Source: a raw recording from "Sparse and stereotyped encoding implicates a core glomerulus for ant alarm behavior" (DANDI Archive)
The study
The authors image odour-evoked calcium responses in the antennal lobe, the brain's first smell centre, of living clonal raider ants (Ooceraea biroi). They ask how alarm pheromones are represented across glomeruli and how alike this is between individuals. Ants received alarm pheromones, general odorants or paraffin oil (negative control).

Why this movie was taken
It is one trial of the unilateral alarm pheromone set, from an adult worker (97-104 days after eclosion). 4-methyl-3-heptanone (3%) was given from 2.3 to 7.3 s. GCaMP6s is expressed in olfactory sensory neurons (ObirOrco-QF2, 15xQUAS-GCaMP6s); their axons end in the glomeruli, which brighten as calcium rises. Right antennal lobe; up is lateral, right is anterior, though the picture may be rotated or mirrored. Two-photon volumes about 1.2 s apart, 40 frames, 0 to 47.18 s; 0.385 µm per pixel. Left: fluorescence, maximum projection of 8 of 33 planes (35-140 µm deep), dim planes brightened. Right: largest dF/F among planes against the first two volumes, black 0% or less, white +150%; falls are not shown. Depth is lost in projection. Sideways shifts were corrected per plane; depth drift and bleaching were not, and movement can cause speckle, patches or bright edges. The recording was not chosen for its content and may be uneventful.

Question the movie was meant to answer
Does fluorescence in the antennal lobe change around the odour period, and if so where, when and for how long, as distinct from movement or drift?

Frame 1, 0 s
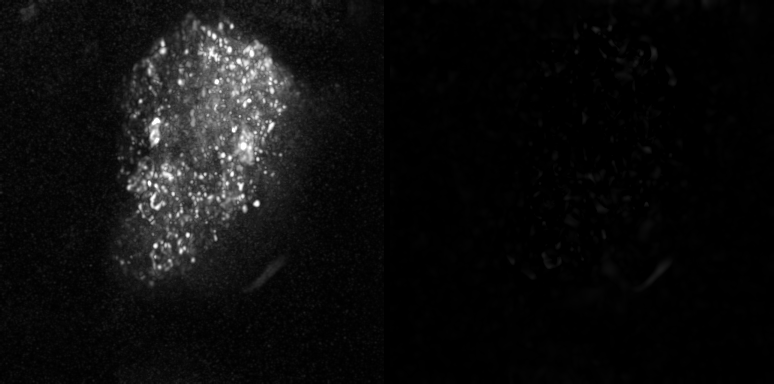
The antennal lobe of this ant is at rest, two seconds before the alarm pheromone arrives. Its olfactory sensory neurons have their cell bodies in the antenna and send axons into the brain, where they end in glomeruli, compact knots of synapse in which they contact projection neurons and local interneurons. In insects generally, neurons sharing a receptor converge on the same glomerulus, so an odour becomes a spatial pattern of active glomeruli; clonal raider ants have about 500. Orco is the co-receptor that odorant receptors need to work, so GCaMP6s here reports calcium in the axons of that large class of sensory neurons, the input to the lobe rather than its output. When 4-methyl-3-heptanone binds its receptors, spikes should open calcium channels in those terminals and brighten particular glomeruli; the trial asks how many, and for how long.

For now, resting GCaMP6s outlines the innervated lobe as dense bright points over a dimmer haze. The points are probably terminals or axon clumps rich in sensor, and do not by themselves mean activity. The dF/F map is almost black, with only faint scattered flecks and a streak outside the lobe. This volume is part of its own baseline, so that darkness sets the zero and cannot exclude spontaneous firing.

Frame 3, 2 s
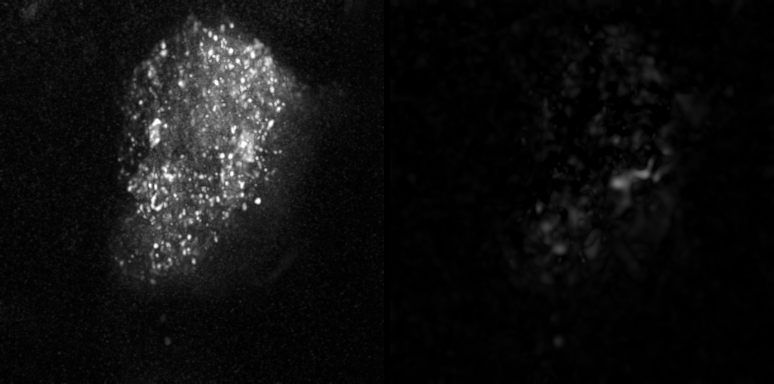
The sensory terminals may be starting to respond, although this volume begins just after odour onset (about 2.4 s against 2.3 s). At about 1.2 s per volume, that leaves little time for 4-methyl-3-heptanone to reach the antenna and for calcium to build up in the axon terminals. The strongest rise in the dF/F map is a branched streak near the lobe's margin, whose rounded inner end averages roughly 40%; softer, weaker patches lie toward the tapered end. A compact, rounded signal is what an active glomerulus should give, so the inner end of the streak is the best candidate.

The rest of the streak is less convincing. It is elongated rather than glomerulus-shaped, and a weaker curved signal already lay close by one volume earlier, before the odour. A small depth shift of the tissue, sliding an axon bundle or a sheath edge through the plane, could produce it; the streak outside the lobe also faded before odour onset. This is also the first volume outside the baseline, so some extra dF/F is expected. Resting fluorescence is nearly unchanged. A true response should strengthen in the same places while odour continues.

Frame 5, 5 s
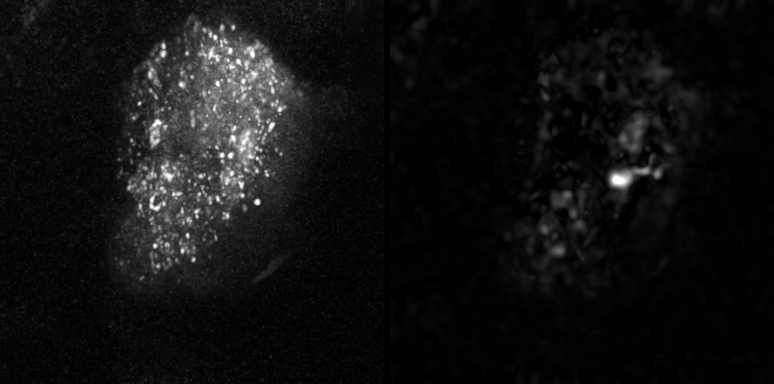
Sensory axon terminals in one small region have most likely raised their calcium, as expected if 4-methyl-3-heptanone is driving the neurons that converge there. The rounded inner end of the marginal streak climbs over two successive volumes, from about 40% to 70% and then to the top of the +150% dF/F scale, without changing place. At roughly 5 by 8 µm, it could be a small glomerulus or the active part of a larger one, and it is now clearly the strongest response candidate. Its branched tail gains much less, so it could be the incoming axon bundle, or still a displaced edge.

A broader, weaker patch has also appeared nearby on the lateral side, perhaps a second glomerulus recruited later or less strongly. A faint pair of spots appears along the opposite margin as well. Patches toward the tapered end change shape between volumes, though one spot persists, so they remain uncertain. The strip outside the lobe is clearer again, suggesting some depth shift, but that would not readily produce such a steady, confined climb. Most of the lobe stays quiet, pointing to sparse input so far.

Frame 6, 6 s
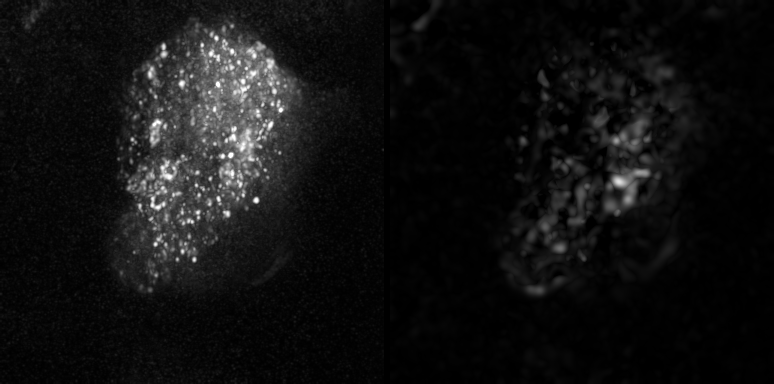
The brain has probably shifted in depth while the odour is still on, so calcium and movement are now mixed. Terminals at the tapered end that were absent a volume ago have come into view, and resting points across the lobe are rearranged. The dF/F map gains speckle through much of the lobe, a curved rim at that end and a stronger strip outside it, none of which needs neural activity. In this kind of preparation the ant is glued down and its antennae are restrained [PMC11265976], so gut or muscle moving inside the head is likelier than a free head movement. It could be a reaction to the alarm pheromone, but one trial cannot show that.

The compact response site remains the brightest, in nearly the same place, though weaker than at 5 s. Its sensory terminals probably still hold raised calcium; the dip could be adaptation, presynaptic inhibition or simply a shift of the glomerulus relative to the sampled planes. The lateral patch also persists, but more broken up. Two patches beside the main site are new, and could be recruited glomeruli or displaced tissue; only persistence once the brain settles would favour recruitment.

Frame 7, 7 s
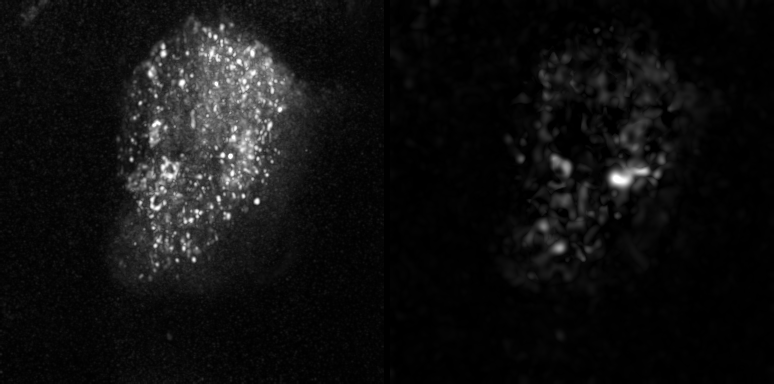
The sensory terminals at the main response site still hold high calcium at the very end of the odour pulse, so the input has lasted through most of the exposure. As the curved rim at the tapered end and the strip outside the lobe fade, this compact site returns to the top of the dF/F scale, level with 5 s. That makes the 6 s dip more likely displacement than adaptation or presynaptic inhibition. The resting terminals have not regained their starting arrangement, however, so a depth offset could add to the signal. GCaMP6s decays slowly, so firing could also have slowed somewhat.

The two patches beside it have largely gone, which argues for displaced tissue rather than recruited glomeruli; the lateral patch has also weakened. The short branch stays bright, and may be axons entering this glomerulus or an adjoining one. Across the lobe a new patch appears on bright ring-like terminals that have sharpened at rest, so refocusing could explain it as well as a later response. The persistent spot near the tapered end remains a weaker candidate.

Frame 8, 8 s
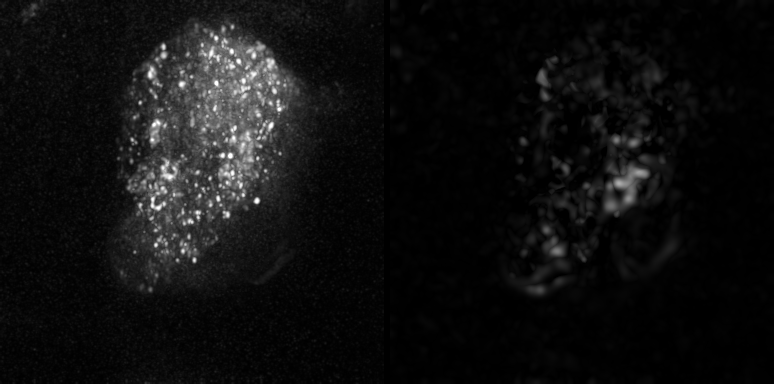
The sensory terminals at the main response site have probably begun to lose a little calcium about a second after the odour ended, although the brain has also shifted again. The curved rim at the tapered end and the strip outside the lobe return, and the resting terminals lie almost as they did at 6 s. The site falls to roughly half its 7 s dF/F, but much of that is the shift. Compared with 6 s, when the lobe lay nearly the same way, the site is about a quarter dimmer, while its short branch is unchanged. That modest loss would fit 4-methyl-3-heptanone starting to leave the antenna.

Patches beside the main site are also back, with smaller ones on its lateral side. Their coming and going with the motion favours displaced tissue, although the shift could instead expose active glomeruli lying between the sampled planes. The patch across the lobe fades as its ring-like terminals blur, which favours refocusing there. Along the opposite margin, the pair of spots faint since 5 s has grown clearer in the same place, a possible second response. The spot near the tapered end persists but broadens beside the moving rim, so it stays ambiguous.

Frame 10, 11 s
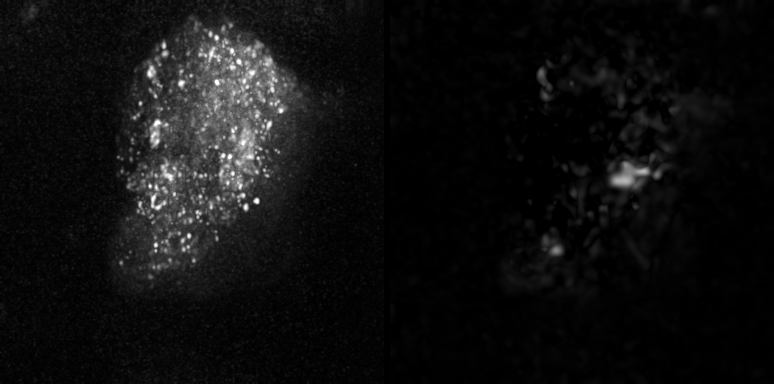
The sensory terminals at the main response site still hold raised calcium more than three seconds after the odour ended, but less than at the peak. As the curved rim and outer strip disappear, the resting terminals at 10 s come close to their 7 s arrangement, yet the site, compact with its branch, recovers only to about 60% of its 7 s dF/F and holds there at 11 s. The 8 s drop was therefore partly displacement and partly a real decline. The remaining signal could reflect 4-methyl-3-heptanone lingering at the antenna, continued firing of the sensory neurons, or slow calcium removal and GCaMP6s decay; this trial cannot separate them.

The patches flanking the site vanish as the tissue settles, weakening the case for recruited glomeruli. The pair of spots along the opposite margin instead holds almost steady through these rearrangements, which strengthens it as a second, weaker response. The spot near the tapered end also stays compact in the same place while the rim beside it goes, making it another candidate. Resting points there are still rearranging, however, so some depth drift remains.

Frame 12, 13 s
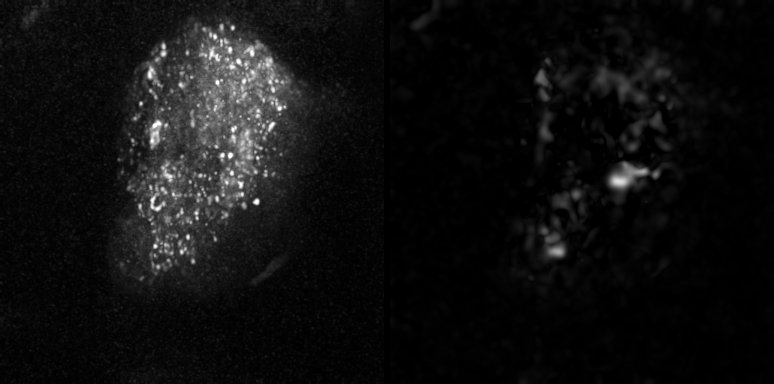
The sensory terminals at the main response site still hold high calcium nearly 6 s after the odour ended. Their signal drops and breaks up at 12 s, then returns at 13 s as a compact spot brighter than at 11 s, with its short branch still attached. Calcium is unlikely to have cleared and refilled that way; another brief displacement fits better, as resting points rearrange and a strip appears outside the lobe. By 13 s the lobe lies much as it did at 5 s, and the site is about a quarter dimmer than then, so any decline is slow and partial.

GCaMP6s usually decays within a few seconds in other neurons, so sensor lag alone probably cannot hold the signal this high. Lingering 4-methyl-3-heptanone or continued firing is more likely, although a lasting depth offset from baseline could contribute.

The spot near the tapered end also dips and then brightens, remaining a plausible further glomerulus, but speckle and shifting terminals surround it. The elongated signal along the opposite margin has built up gradually since 5 s and holds at 12 s even as the main site breaks up. Terminals of a second responding glomerulus would behave that way better than a sliding edge, although it does follow the lobe's border.

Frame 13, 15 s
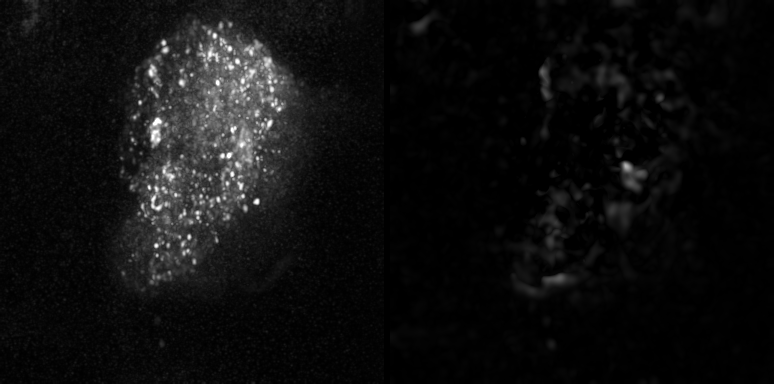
The brain has probably shifted in depth again, so the sensory terminals cannot yet be said to have returned to rest about 7 s after the odour ended. At the main response site, the compact core gives way within one volume to three dimmer fragments lying toward its former branch. The curved rim at the tapered end and a broad patch flanking the site return, as in the earlier displacements at 6 and 8 s, while the strip outside the lobe blurs at rest. Calcium may be falling underneath, as sensory firing wanes or 4-methyl-3-heptanone clears, but uniform clearance should dim the glomerulus in place rather than split it.

The spot near the tapered end has lost its compact shape, leaving faint patches and a separate bright rim farther out. That weakens my case for a second responding glomerulus, although displacement could also be hiding one. Recovery of both sites once the tissue settles would favour lasting input; continued dimness would favour true decay.

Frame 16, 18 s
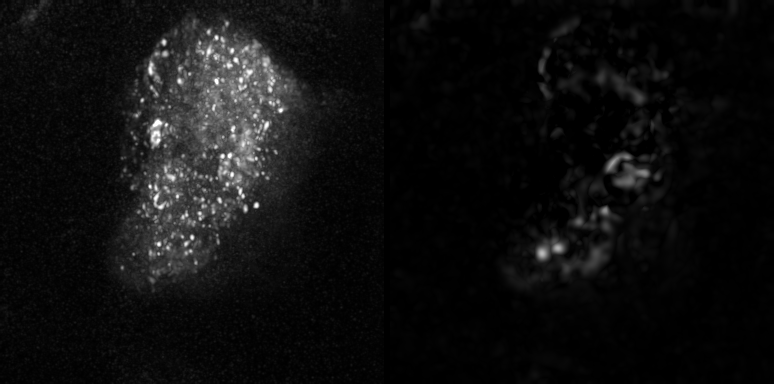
The sensory terminals at the main response site have probably kept raised calcium for about 9 s after the odour ended. The compact core and its branch return together at 16 s and hold at 17 s, so the breakup at 15 s was mostly displacement, not clearance. By 18 s the core has dimmed and a curved edge wraps one side, while the flanking tissue rearranges; another brain shift explains that shape better than calcium falling evenly in place. Lingering 4-methyl-3-heptanone or continued firing could sustain the signal, but a lasting depth offset remains possible.

Near the tapered end, the earlier spot returns in its old place at 16 s, and a second round spot appears beside it, nearer the lobe's tip, within one volume. Both persist through 18 s, even as the main site distorts. The first spot's return partly revives the case for another input there, since it has been present since early in the odour. The newcomer's sudden arrival is more like bright terminals entering the sampled planes than a gradual late odour response.

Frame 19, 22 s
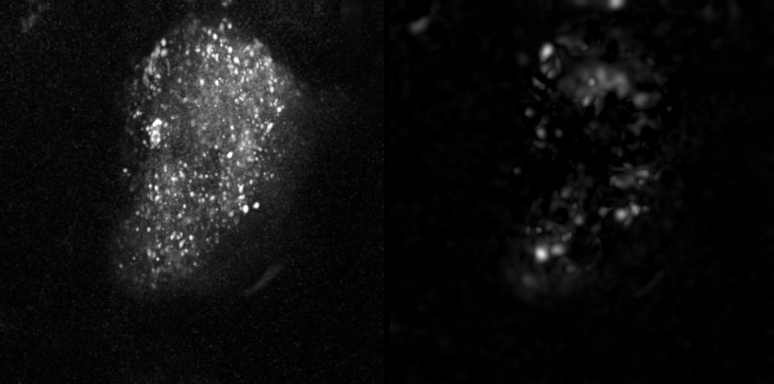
The sensory terminals at the main response site have dimmed about 12 to 15 s after the odour ended, but whether they have lost calcium is unclear. At 19 and 21 s the curved edge is gone and the site keeps its place and branch, yet its core stays at about a fifth of its 17 s level instead of recovering as after earlier displacements. Waning firing as 4-methyl-3-heptanone clears would fit. From 18 s, however, the resting terminals lie farther from their starting arrangement than at any earlier time, so a glomerulus carried off the sampled planes would look the same. By 22 s speckle spreads through the lobe and an elongated structure appears outside it, and the core, slightly brighter but in fragments, is probably moving.

Of the two spots near the tapered end, the newcomer brightens at 19 s and stays high while the earlier one weakens, then partly recovers at 22 s. Terminals fixed in a new depth position explain the newcomer more easily than odour input rising so late. The broad patch in the lobe's wide end builds over several volumes; its diffuse shape favours drift, but late or spontaneous activity is not excluded.

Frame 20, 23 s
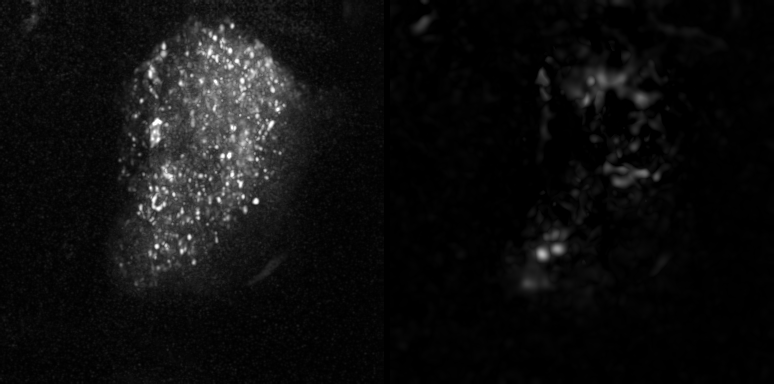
The brain has probably shifted in depth again, so this volume adds little about whether the pheromone-driven input has ended. Several isolated signals vanish together within about 1.2 s: the oval at the wide end, the spots along the opposite margin and the bright pair on the tapered side of the main site. As that pair goes, one of two bright resting terminals there disappears, while ring-like terminals across the lobe come into view. Such abrupt, scattered losses fit terminals leaving the sampled planes better than calcium being pumped out.

At the main site the sensory terminals show a split, curved band, slightly brighter than at 22 s but without the former compact core. Some calcium may remain, yet the band could be a displaced edge, so decay is neither confirmed nor reversed.

The two spots near the tapered end become more equal, so the weaker one had not simply declined. The broad wide-end patch dims only slightly, consistent with slow drift.

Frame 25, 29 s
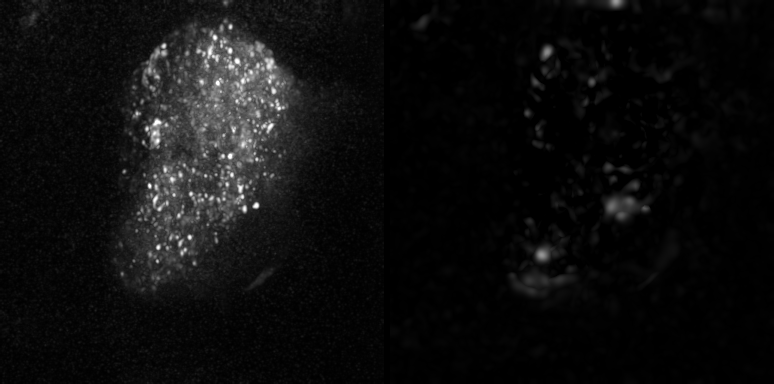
The sensory terminals at the main response site probably still hold some raised calcium about 21 s after the odour ended, although less than at their peak. The core rounds up at 24 s, almost vanishes at 25 and 27 s, then returns compact in place at 28 s before disappearing again. A partial decline is possible, but the terminals had not simply returned to rest. A lasting depth offset could still explain the remainder.

A glomerulus-sized patch beside the site brightens at 25 and 29 s, both times with the curved rim at the tapered end and a weak core. That pairing repeats earlier displacements, so it is more likely tissue moving through the sampled planes than new input.

The broad wide-end patch lasts through 28 s, then vanishes in one volume as resting terminals rearrange, which favours displacement. Near the tapered end, the spot that persists is the one that arrived at 16 s, while the spot present during the odour flickers, so a long-lasting odour-driven input there loses support.

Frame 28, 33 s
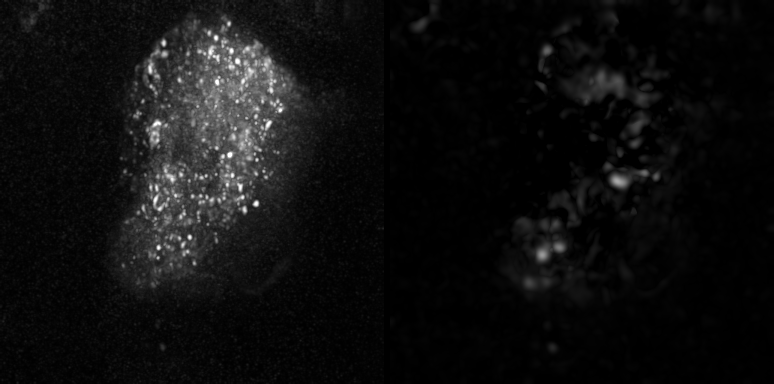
The sensory terminals at the main response site brighten again about 25 s after 4-methyl-3-heptanone ended, so this rise cannot be a direct response to the pulse. The core is missing at 30 s, with only its thin branch faintly visible, dim at 31 s, then compact and bright at 33 s in its old place. Renewed firing could do this, but the glomerulus moving back into the sampled planes is likelier, because the broad wide-end patch rebuilds over the same volumes and speckle spreads between them. At 5 s I argued that displacement would not readily give a steady, confined climb; this one, with no odour, weakens that argument, though it reaches only about half the 5 s dF/F and the earlier rise came with far less change elsewhere.

The patch beside the site vanishes within one volume along with the curved rim, again favouring displacement. The late-arriving spot near the tapered end stays bright throughout, and its earlier neighbour returns from 31 s. Because the brighter one appeared only at 16 s, a fixed depth offset suits it better than lasting odour-driven calcium.

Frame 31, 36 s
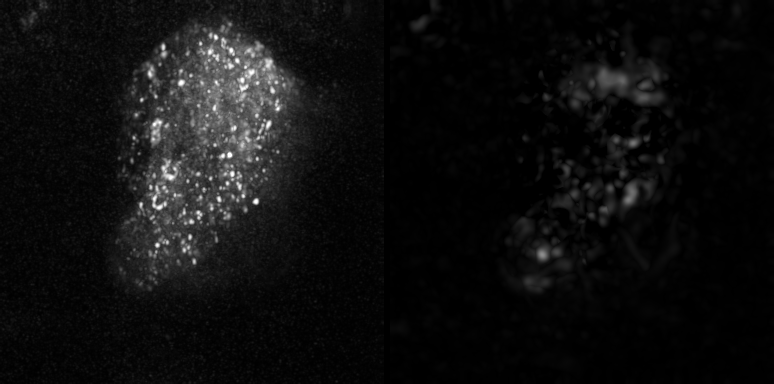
The sensory terminals at the main response site are most likely being carried out of the sampled planes again, about 27 to 29 s after the odour ended. The bright core of 33 s breaks into dim fragments within one volume and stays dim through 36 s. GCaMP6s generally releases calcium too slowly for such a loss, which supports my reading of the 33 s brightening as displacement rather than renewed firing.

As the core goes, the glomerulus-sized patch beside it builds over 35 and 36 s, while speckle spreads and resting terminals rearrange. That exchange repeats 25 and 29 s. The curved rim at the tapered end is clearest at 34 s, before the patch peaks, so their pairing is looser than I suggested.

The broad wide-end patch persists and brightens slightly, fitting continued drift. One spot near the tapered end stays bright while its neighbour fades; lasting calcium there remains possible, but nothing now tracks the odour.

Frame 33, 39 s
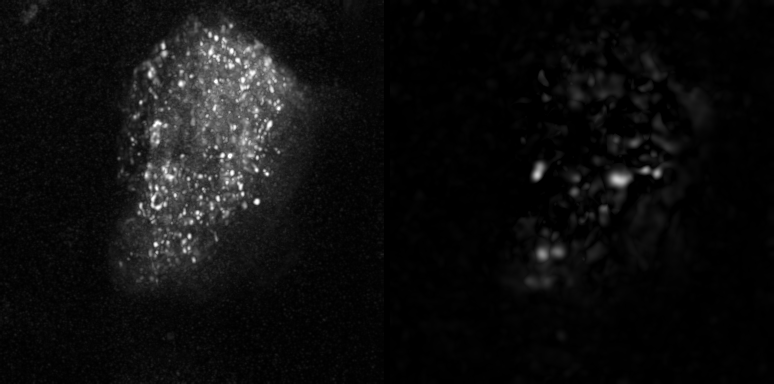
The sensory terminals at the main response site reappear bright about 32 s after the odour ended, most likely because the glomerulus has moved back into the sampled planes. The site is still fragmented at 38 s, then regains its compact core and short branch within one volume, just as the patch beside it vanishes. That exchange repeats 33 to 36 s in reverse. Its raised dF/F shows that the site had not lastingly returned to baseline. Prolonged calcium remains possible, but so does a depth offset since the first two volumes.

Across the lobe, an oval near the ring-like terminals switches on at 38 s and holds at 39 s, while the main site changes completely. Spontaneous firing could do this, but bright terminals entering a plane are likelier, because resting points there are also rearranging.

The broad wide-end patch fades mostly between 38 and 39 s, again suggesting displacement. Near the tapered end, the weaker spot recovers to nearly match its neighbour, so its dimming at 36 s was not a lasting loss of calcium.

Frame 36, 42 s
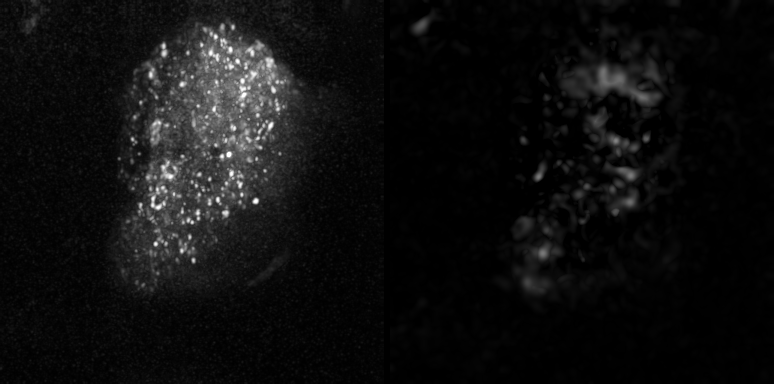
The sensory terminals at the main response site are probably displaced again about 35 s after the odour ended, so their loss of signal cannot be called calcium clearance. The core dims at 40 s, stays compact with its branch at 41 s, then within one volume gives way to a wedge-shaped fragment and a patch beside it. At the same moment a strip appears outside the lobe at rest and speckle spreads, the same combination as in earlier displacements.

The broad wide-end patch rebuilds steadily from 40 s, before the core is lost, so slow drift probably accompanies the abrupt shift. Late spontaneous activity is not excluded, but a structure well outside the lobe also brightens from 41 s.

The oval across the lobe fades over three volumes, initially while the core persists. That gradual fall suits calcium decay after spontaneous firing better than I allowed at 39 s, though drift fits too. Near the tapered end, one spot persists as its neighbour disappears, leaving lasting input there unproven.

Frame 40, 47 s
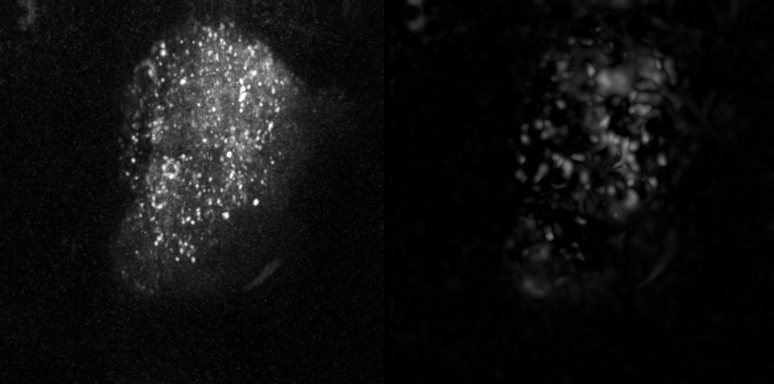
The sensory terminals at the main response site have probably not changed their calcium in step with these swings; the brain is still shifting about 40 s after the odour ended. The core brightens at 44 s, dims sharply at 45 s, and by 47 s is lost among speckle while the patch beside it returns, as in earlier displacements. Resting terminals rearrange and the strip outside the lobe reappears from 46 s. The oval across the lobe brightens again at 44 s together with the core before fading, which weakens the simple calcium decay I considered at 42 s.

The persistent spot near the tapered end weakens from 45 s and breaks into flecks by 47 s. Resting terminals rearrange strongly between 45 and 46 s but little between 46 and 47 s, so its final loss is not clearly displacement. The broad wide-end patch peaks at 44 to 45 s, far too late for the odour.

Overall, the compact rise to 5 and 7 s remains the best evidence for sparse pheromone-driven input. The signal along the opposite margin, which grew from 5 s, peaked near 12 to 13 s and faded gradually to near baseline by about 30 s, is the best candidate for a second glomerulus. How long the main response lasted cannot be fixed here: this trial has no clean return to baseline, and no control recording is shown for comparison.

